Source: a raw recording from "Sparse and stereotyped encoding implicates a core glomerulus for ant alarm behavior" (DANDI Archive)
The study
The authors image odour-evoked calcium responses in living ants given alarm pheromones, general odorants or paraffin oil (negative control), to ask how alarm pheromones are represented across glomeruli and how alike this is between individuals.

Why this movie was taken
It is one of many recordings, from the unilateral alarm pheromone set, and was not chosen for what it shows. A worker 92-99 days into adulthood (ObirOrco-QF2, 15xQUAS-GCaMP6s, ie1-DsRed) received 48% 4-methyl-3-heptanone from 2.3 to 7.3 s. GCaMP6s in olfactory sensory neuron axons brightens as calcium rises. Right antennal lobe; up is lateral, right anterior, though the picture may be rotated or mirrored. Left panel: fluorescence, dim planes brightened. Right panel: largest dF/F among planes against the first two volumes, black 0% or less to white +150%; falls are not shown. 40 volumes, about 1.2 s apart, 0 to 47.18 s; 0.385 µm per pixel. Each frame is a maximum projection of 8 of 33 planes (35-140 µm deep, 15 µm apart), so depth is lost. Sideways movement was corrected per plane; movement or depth drift can still cause speckle, patches or bright edges at right. Bleaching was not corrected.

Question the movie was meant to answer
Does fluorescence in the antennal lobe change around the odour pulse, and if so where, when and for how long?

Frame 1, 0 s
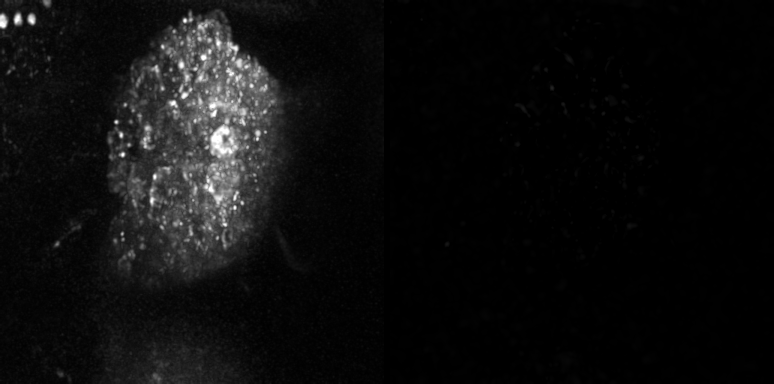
The antennal lobe is the ant's first olfactory relay. Olfactory sensory neurons in the antenna send axons here, and in insects generally those sharing a receptor converge on the same glomerulus, where they synapse onto projection neurons and local interneurons. Clonal raider ants have about 500 glomeruli, matching a greatly expanded odorant receptor family. Most of these receptors work with the co-receptor Orco, so the Orco driver puts GCaMP6s in the sensory axons, and the signal reports input to the lobe rather than its output. When an odorant opens receptor channels, spikes reach the terminals, calcium enters and GCaMP6s brightens. The coming pulse of 4-methyl-3-heptanone, an alarm pheromone, tests whether that input is broad or confined to a few glomeruli.

For now the axons are at rest. Resting GCaMP6s outlines a lobe packed with puncta and short strands, probably axon bundles and terminals, with depths overlaid. One glomerulus in the presumed anterior half stands out as a bright ring around a dim core, consistent with sensory terminals concentrated in its outer shell. Its brightness could reflect dense axons, strong expression or high resting calcium, so it does not show an odour response. The dF/F panel is nearly empty, as expected because this volume helps define the baseline; its few specks are probably noise or slight motion.

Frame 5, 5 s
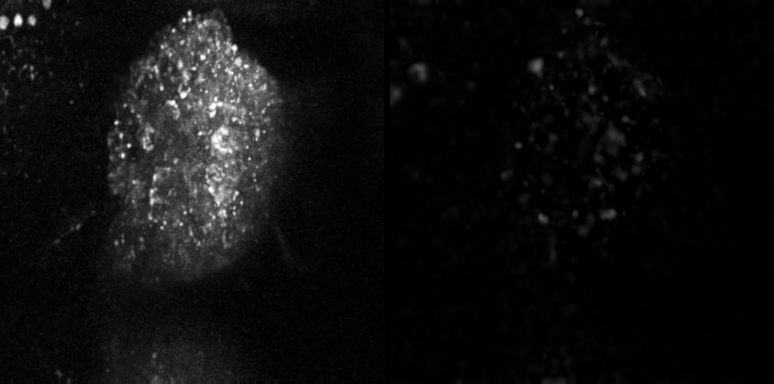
The alarm pheromone has now been on for nearly 3 s, yet the sensory axons show no broad calcium rise across the lobe. Most of the lobe keeps its resting GCaMP6s level, so any input so far is sparse, weak or still arriving. The strongest change is a compact patch at the presumed posterior-lateral edge, which brightens only between 4 and 5 s. Terminals of one receptor type filling a single glomerulus could produce that, but a similar patch appears outside the lobe at the same time, so persistence alone would not make it a response; it should also recover, and recur in other trials.

The scattered dF/F speckle is probably mostly tissue movement. The first two volumes are the baseline, so speckle could not show before about 2 s, and its start at odour onset carries no weight. The axon texture already differed between those two pre-odour volumes, and it changes again by 2 s as the bright glomerulus turns from a closed ring into a crescent. The brain is probably shifting slightly in depth, exposing different slices of the same terminals, and this shift began before the odour rather than as a reaction to it.

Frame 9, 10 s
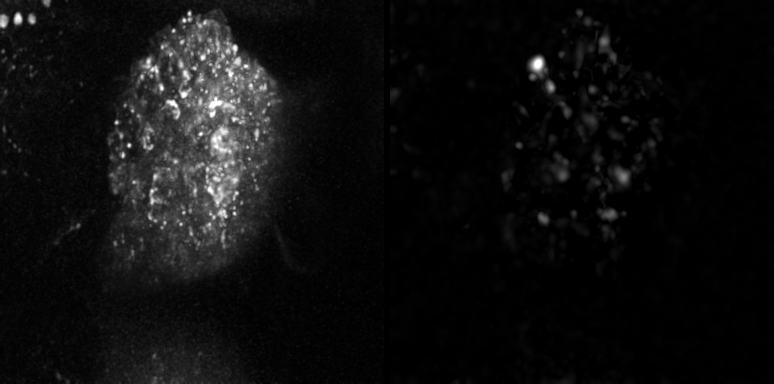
One small group of sensory terminals just medial to the bright glomerulus is now probably answering the pheromone. Its dF/F rises in every volume from 6 s, from about 20% to 60% by 10 s, while the lobe as a whole barely changes. In a repeat trial of the same ant, terminals in this same place give by far the strongest rise, over the same seconds, and two other ants given this odour light a patch in a similar anterior position. Recurrence and position favour one receptor type's input over drift. In two-month-old workers 4-methyl-3-heptanone typically activates only about two glomeruli (PMC11265976), and one, PG_b, responds to both alarm pheromones; this could be it, but position alone does not settle that. That the rise continues nearly 3 s after the odour ended is not against it, since the other trials do the same.

The posterior-lateral patch is brighter, near the top of the scale by 10 s, but less convincing. The repeat trial shows only a rise of about 30% there, so much of this one may be axons shifting into a sampled plane. A spot just medial and anterior to it strengthens too and also recurs in the repeat, making it a weaker second candidate. A ring-like patch near the lobe's centre appears abruptly at 6 s and does not recur.

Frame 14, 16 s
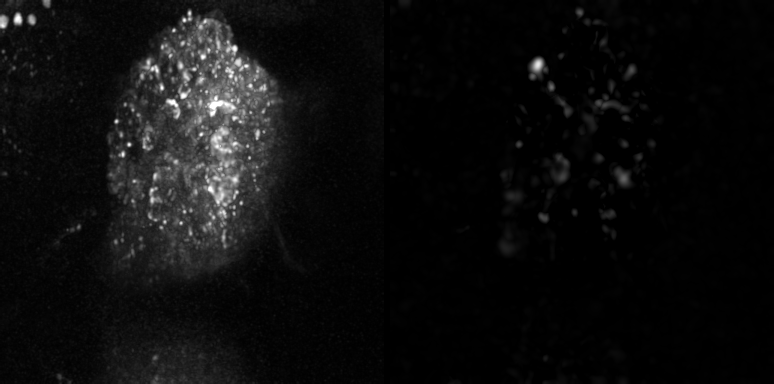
The terminals medial to the bright glomerulus reach their peak at 11 s, about 70% above baseline, and have begun to decline by 16 s, to roughly 45%. That is almost 9 s after the pheromone ended and slower than GCaMP6s decay alone would normally explain, so the receptor neurons are probably still being driven, perhaps by residual pheromone. The same terminals peak at 11 s and decline slowly in the repeat trial, so this is probably how this input behaves rather than drift. The spot medial and anterior to the posterior-lateral patch weakens as well. The posterior-lateral patch holds close to its peak through 15 s and dims slightly at 16 s; its centre is near the top of the dF/F scale, so an earlier fall could be hidden.

Drift is clearly contributing elsewhere. A thin dF/F arc appears abruptly at 11 s along the brightly labelled strand lateral to the bright glomerulus, as the strand itself looks more continuous, and soft patches emerge late at the medial-posterior edge. The central ring wavers, then is clearer at 15 to 16 s, so its link to the pulse remains weak.

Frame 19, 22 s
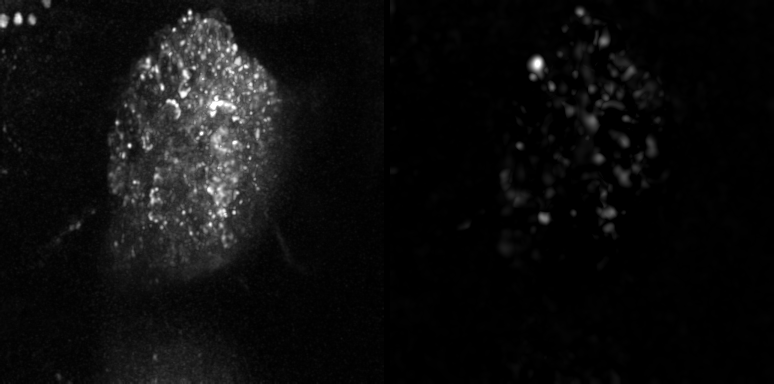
The terminals medial to the bright glomerulus are still raised nearly 15 s after the pheromone ended, wavering between about 35% and 50% above baseline and near half their peak at 22 s. A slow, uneven decline of this kind fits continued firing to lingering pheromone with some movement on top.

The posterior-lateral patch behaves differently. It dips by about a third from its peak at 19 s, then is as bright at 22 s as at any point in this interval. A rebound without a second pulse fits poorly with simple GCaMP6s decay. It favours drift bringing labelled terminals into a sampled plane, although a smaller calcium rise beneath it remains possible.

The central ring fades after 17 s and is nearly gone by 22 s. That could be calcium clearing from one glomerulus, but its wavering makes a depth shift equally plausible.

Meanwhile, weak patches multiply through the anterior and lateral lobe from 18 to 19 s. Their late, scattered build-up, with the resting axon texture changing and a speck on a fibre outside the lobe brightening, probably reflects slow tissue movement rather than newly recruited glomeruli.

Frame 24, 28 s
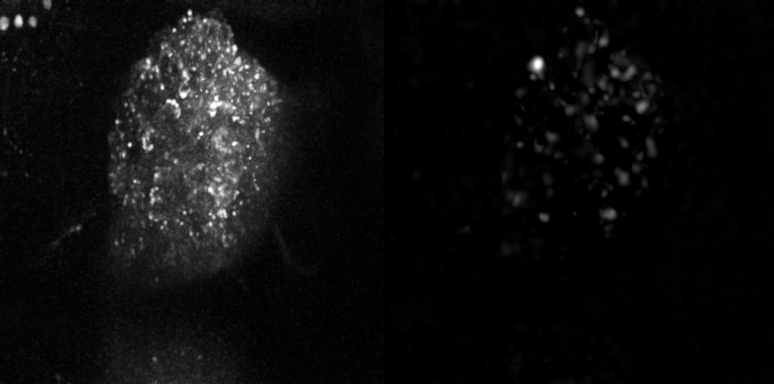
The terminals medial to the bright glomerulus continue their slow recovery almost 21 s after the pheromone ended, now mostly 25 to 35% above baseline, about half their peak or less. Terminals in the same place decline over a similar time in the repeat trial, which supports a slowly ending calcium response, although gradual bleaching of the lobe makes the fall look somewhat faster than it is.

The posterior-lateral patch does not share this recovery. It stays near the top of the dF/F scale, dipping only slightly around 23 s and full again by 27 to 28 s. This plateau weighs further toward labelled terminals having shifted into a sampled plane, with an early calcium rise beneath it not ruled out.

Elsewhere the patches change independently. The arc along the strand lateral to the bright glomerulus fades after 23 s as the strand itself dims, while an anterior-lateral spot grows from 24 to 27 s and holds. A patch at the anterior edge flares at 24 s and weakens again. Around them, weak patches strengthen at 28 s. With no new stimulus, terminals gaining and losing signal at different times probably reflect continuing small depth shifts, though spontaneous activity in single glomeruli could add to them.

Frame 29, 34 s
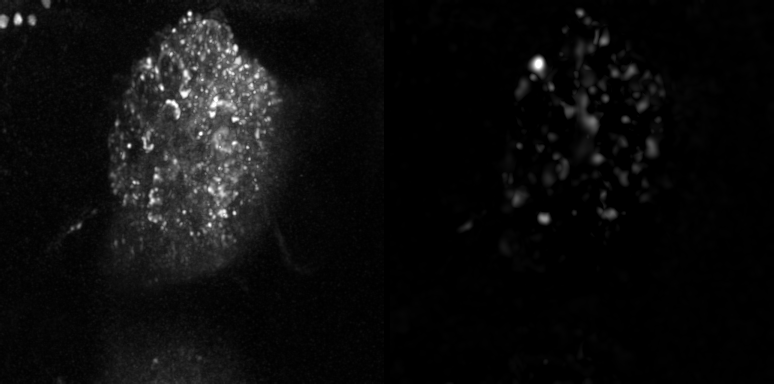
The terminals medial to the bright glomerulus keep losing signal, down to about 15 to 35% above baseline nearly 27 s after the pheromone ended, while much of the rest of the lobe holds a patchwork that now changes together. The posterior-lateral patch dims slightly at 30 to 31 s and is full again by 33 to 34 s, and several weaker patches follow the same dip and recovery. Terminals of different receptor types could share such timing if lingering odour or global activity drove them, but a small depth shift is simpler, because a fibre outside the lobe also brightens from 30 s while the resting axon texture rearranges.

New changes appear where no response was seen. Near the lobe's centre, beside the brightly labelled strand, soft patches strengthen from 33 s and nearly merge by 34 s, and the central ring flickers back at 34 s. An elongated patch emerges just medial to the posterior-lateral one at 29 s and grows steadily. Their late onset argues against a direct pheromone response, although spontaneous calcium entry is possible. The anterior-lateral spot meanwhile fades, so not every terminal follows the shared trend, as expected if movement exposes some and hides others.

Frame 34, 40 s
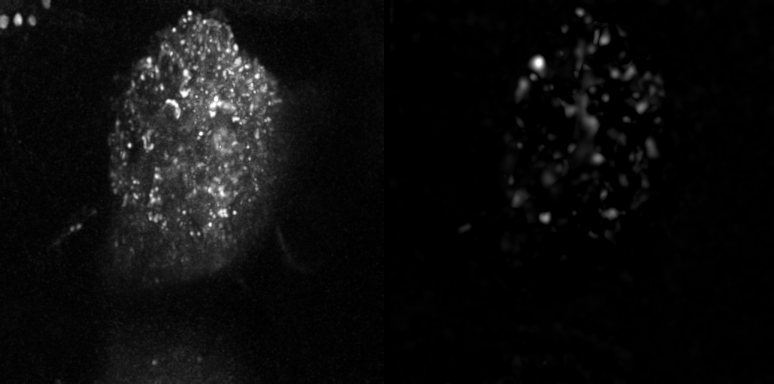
The terminals medial to the bright glomerulus are close to baseline, about 10 to 17% raised from 36 to 40 s, nearly 33 s after the pheromone ended, and nothing resembles a new odour response. Their near-complete recovery, beside patches that do not recover, separates a probable calcium response from signal gained by movement. The posterior-lateral patch stays near the top of the dF/F scale, with at most a slight dip at 36 s. The soft central patches also persist, a little weaker from 36 to 38 s and partly recovered by 40 s. Brief spontaneous calcium events should rise and decay within seconds, so patches that hold this long fit better with terminals resting at a slightly shifted depth.

Small local changes continue. The elongated patch just medial to the posterior-lateral one, present since 29 s, keeps strengthening, while a curved patch in the medial half breaks up and fades. Such opposite changes could reflect separate glomeruli, but residual movement is simpler. The posterior-lateral plateau still leaves open whether some calcium contributed to its early rise.

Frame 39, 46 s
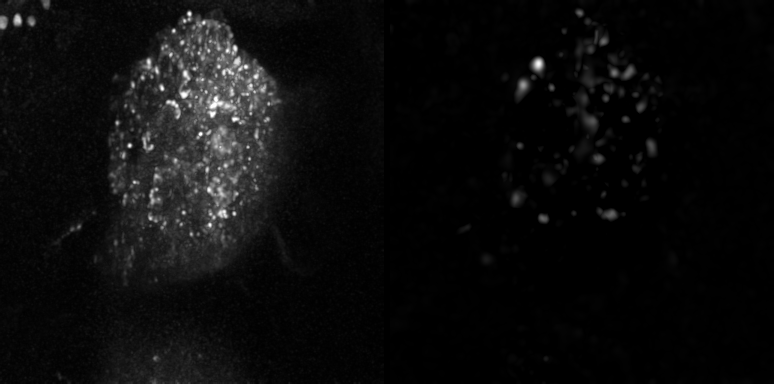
The terminals medial to the bright glomerulus have returned to baseline by 44 to 46 s, almost 39 s after the pheromone ended. Their brightness is now below its starting level by about the same fraction as the lobe average, as expected if calcium has cleared and only bleaching remains. The posterior-lateral patch shares no such return and stays near the top of the dF/F scale, while the elongated patch just medial to it strengthens until about 45 s and then holds. Many weaker patches thin out, and the soft central ones dim by 45 to 46 s. This fading could be calcium clearing or bleaching, but neither explains why fine axon strands become clearer along the medial-posterior margin at 45 to 46 s, with a faint dF/F patch beside them. Labelled axons shifting into a sampled plane is simpler.

Overall, the pheromone evoked no visible lobe-wide input. The patch medial to the bright glomerulus is the best candidate for a responding glomerulus, since it rises during the pulse, peaks near 11 s, recovers, and does the same in a repeat trial. The posterior-lateral patch is brighter but never recovers, so drift probably supplies most of it. A paraffin oil trial would still be needed to tie the response to the pheromone.

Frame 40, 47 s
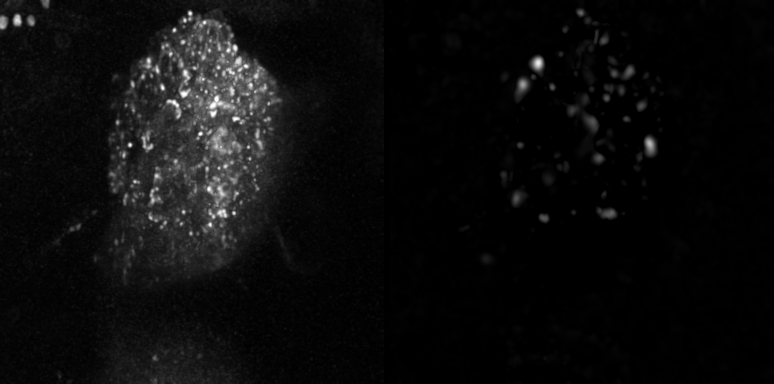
One small group of sensory terminals at the anterior edge of the lobe brightens in the last volume, almost 40 s after the pheromone ended, roughly doubling its dF/F from 46 s while most neighbouring patches barely change. This patch has waxed and waned since a flare at 24 s, so it is not newly recruited. A spontaneous calcium rise in one glomerulus could do this, but so could labelled axons at the lobe margin tipping in and out of a sampled plane. With no later volume to show a decay, the two cannot be separated, and the long delay argues against a direct odour response.

Elsewhere the soft patches in the lateral half keep fading and the speck on the fibre outside the lobe dims, while a weak central patch strengthens slightly. Such mixed changes fit continuing small movement. The posterior-lateral patch and its elongated neighbour stay strongly raised to the end, whereas the terminals medial to the bright glomerulus remain at baseline, so the probable pheromone response is over.

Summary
In the antennal lobe, olfactory sensory neurons pass odour information to projection neurons and local interneurons, glomerulus by glomerulus. GCaMP6s here reports calcium in Orco-positive sensory axons, so the movie shows input to the lobe rather than its output. At 0 s these axons were at rest, with one glomerulus labelled as a bright shell around a dim core. During and after the alarm pheromone pulse (2.3 to 7.3 s) no lobe-wide calcium rise appeared. Terminals just medial to the bright glomerulus brightened from about 6 s, peaked near 11 s at about 70% above baseline, declined slowly and were back at baseline by 44 to 46 s. A compact posterior-lateral patch rose higher, from 4 to 5 s, but never recovered, apart from a dip of about a third at 19 s. Other patches came and went: a central ring faded by 22 s, an elongated posterior-lateral patch grew from 29 s, soft central patches strengthened around 34 s, and an anterior-edge patch flickered from 24 s and brightened at 47 s. Resting axon texture kept rearranging from before the pulse, so slow depth drift probably caused much of this.

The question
Largely answered: fluorescence changed around the pulse in a small, localised way. The best supported response is the patch medial to the bright glomerulus, rising from about 6 s, peaking near 11 s and staying above half its peak until about 23 to 28 s. A repeat trial of the same ant gives a stronger rise in the same place with nearly the same time course, and two other ants given this odour light a similarly placed anterior patch, so one glomerulus probably responded. This fits the sparse responses reported for this pheromone, about two glomeruli in two-month-old workers (PMC11265976). The brightest change, the posterior-lateral patch, is probably mostly drift, because it lacks recovery; the repeat trial shows only about 30% there, so a small response beneath it is possible. The spot beside it is a weaker second candidate. Weak responses, unsampled planes and falls in fluorescence could be missed, and no paraffin oil trial was compared, so the pheromone itself is the probable rather than proven cause.

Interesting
1. Sensory terminals form rings and crescents, clearest in the bright glomerulus (about 11 µm across) at 0 s. They may occupy glomerular shells, leaving cores to other neurites or to Orco-negative input. In another ant a responding patch also lights as a ring, which supports this. Moderately confident for those glomeruli, less so elsewhere, because planes are overlaid. Test: finely spaced stacks with synaptic and projection neuron labels.

2. The bright glomerulus loses its sharp ring and about 40% of its brightness by the end, against about 20% for the whole lobe, and it fades by about half in the repeat trial. Drift, or bleaching on top of it, is likely; reduced resting calcium or presynaptic inhibition is possible. Low confidence, since the dF/F panel hides falls. Test: plot signed dF/F against a calcium-insensitive label in the same axons, and block GABA receptors.

3. Single patches brighten long after the pulse: the elongated one beside the posterior-lateral patch (growing from 29 to 45 s) and the anterior-edge one (24 and 47 s). Spontaneous firing in one receptor type could do this, but drift is at least as likely. Low confidence. Test: long odour-free recordings with depth correction, repeated after blocking spikes.

4. The probable response long outlasts the 5 s pulse, in this trial and in the repeat. Residual pheromone at the antenna or prolonged receptor firing could sustain it. Moderately confident of the slow decay, not of its cause. Test: record from the antenna while measuring odour clearance.

